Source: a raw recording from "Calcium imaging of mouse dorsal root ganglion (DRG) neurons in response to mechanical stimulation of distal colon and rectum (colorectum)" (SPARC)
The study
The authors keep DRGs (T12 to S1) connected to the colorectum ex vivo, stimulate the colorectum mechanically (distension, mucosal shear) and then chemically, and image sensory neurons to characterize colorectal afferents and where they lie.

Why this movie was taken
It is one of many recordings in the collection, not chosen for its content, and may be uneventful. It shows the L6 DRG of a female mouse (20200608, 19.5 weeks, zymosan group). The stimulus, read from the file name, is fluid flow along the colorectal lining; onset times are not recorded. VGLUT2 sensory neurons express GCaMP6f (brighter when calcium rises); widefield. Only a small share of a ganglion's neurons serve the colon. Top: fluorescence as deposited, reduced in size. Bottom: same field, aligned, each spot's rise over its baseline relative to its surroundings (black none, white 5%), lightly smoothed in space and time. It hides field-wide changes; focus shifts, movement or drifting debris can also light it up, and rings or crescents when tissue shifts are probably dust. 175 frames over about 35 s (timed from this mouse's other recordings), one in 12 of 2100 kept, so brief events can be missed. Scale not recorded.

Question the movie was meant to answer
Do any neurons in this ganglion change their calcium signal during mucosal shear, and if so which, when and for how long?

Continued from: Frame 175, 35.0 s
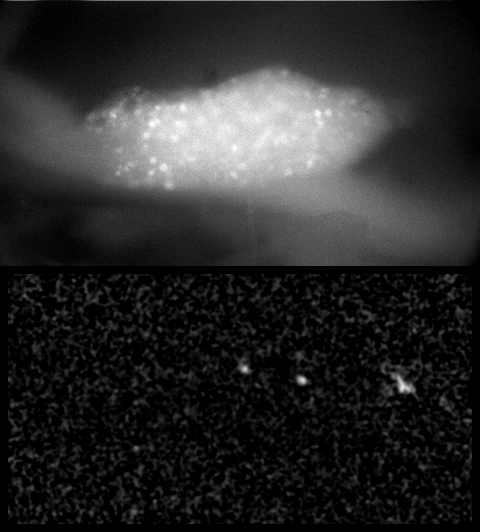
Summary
Sensory somata in the L6 ganglion report firing because spikes open calcium channels and GCaMP6f brightens until the calcium is cleared, within 1–2 s in comparable DRG recordings [PMC6513768], so longer rises imply repeated spiking. Apart from a few weak rises, one steady spot beside the bright cluster and one bout at the lower margin (about 3.4–8 s), the ganglion stayed mostly quiet until 8.0 s. About nine neurons then loaded calcium, nearly all within a second: one in the middle, one between cluster and tip, three at or near the convex margin, a pair between crest and cluster, and two below the cluster. Several also brightened in the raw fluorescence.

Clearance followed a different course in each cell. The central neuron's response lasted about 7 s, the last to join fired two bursts of about 2 and 3 s, and most had cleared by 19–21 s. The crest-side soma of the pair stayed raised until about 28 s, and a lower-margin neuron in the opposite half from about 17.3 s to 28–30 s. From 28.4 s a smaller second round began, and two somata were still loaded at 35.0 s. The shape-changing patch beyond the tip was probably moving tissue or debris.

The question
Yes, several neurons change their calcium signal, and shear is the likely drive for the main group, though not proven. About nine compact somata are clearly raised at 9.5 s, almost none were at 0.0 s, and about four remain strongly raised at 14.1 s. Bouts last from under 2 s to about 19 s, the longest in the crest-side soma between crest and cluster; its neighbour and the convex-margin neuron were raised for about 12 s.

The ganglion itself moved by only a few percent of a soma's width, and sites between these somata showed no comparable rise, so movement is an unlikely cause. In another shear recording of this ganglion, most of the same sites rise together within about half a second. In two recordings labelled as probable distension, the central, convex-margin, cluster-to-tip and cluster-side somata rise in up to four steps about 6.5 s apart, though not every soma at every step. This fits afferents driven by both shear and distension, a known L6 class [PMC6513768]. Without flow timing, the exact latency, and which late bouts belong to the stimulus, cannot be given.

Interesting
1. Neurons started nearly together but stopped separately, and adjacent somata sometimes changed in opposite directions. One stimulus may have reached afferents with different adaptation. Confidence is high for the pattern and moderate for a stimulus-driven start, but flow could also act through pressure or gut contraction. Repeated, time-stamped shear trials with pressure recording and no-flow controls would test it.

2. The lower-margin neuron in the opposite half kept its own schedule: it fired before the group began and again as the group fell silent, and it showed no clear rise in the other shear recording. It may be spontaneously active, perhaps sensitized by zymosan, or serve another target. Confidence is moderate for its separate timing, low for its identity. Retrograde tracing from the colorectum, cutting the nerve supply, and comparison with saline-treated mice would help.

3. The tip-ward neuron below the cluster responded strongly in both shear recordings but little or not at all in the two distension recordings, as a mucosal afferent would. Confidence is low, since there are few trials and focus may differ between recordings. Alternating shear and distension at one focal plane, with tracing of its ending to the mucosa, would test it.

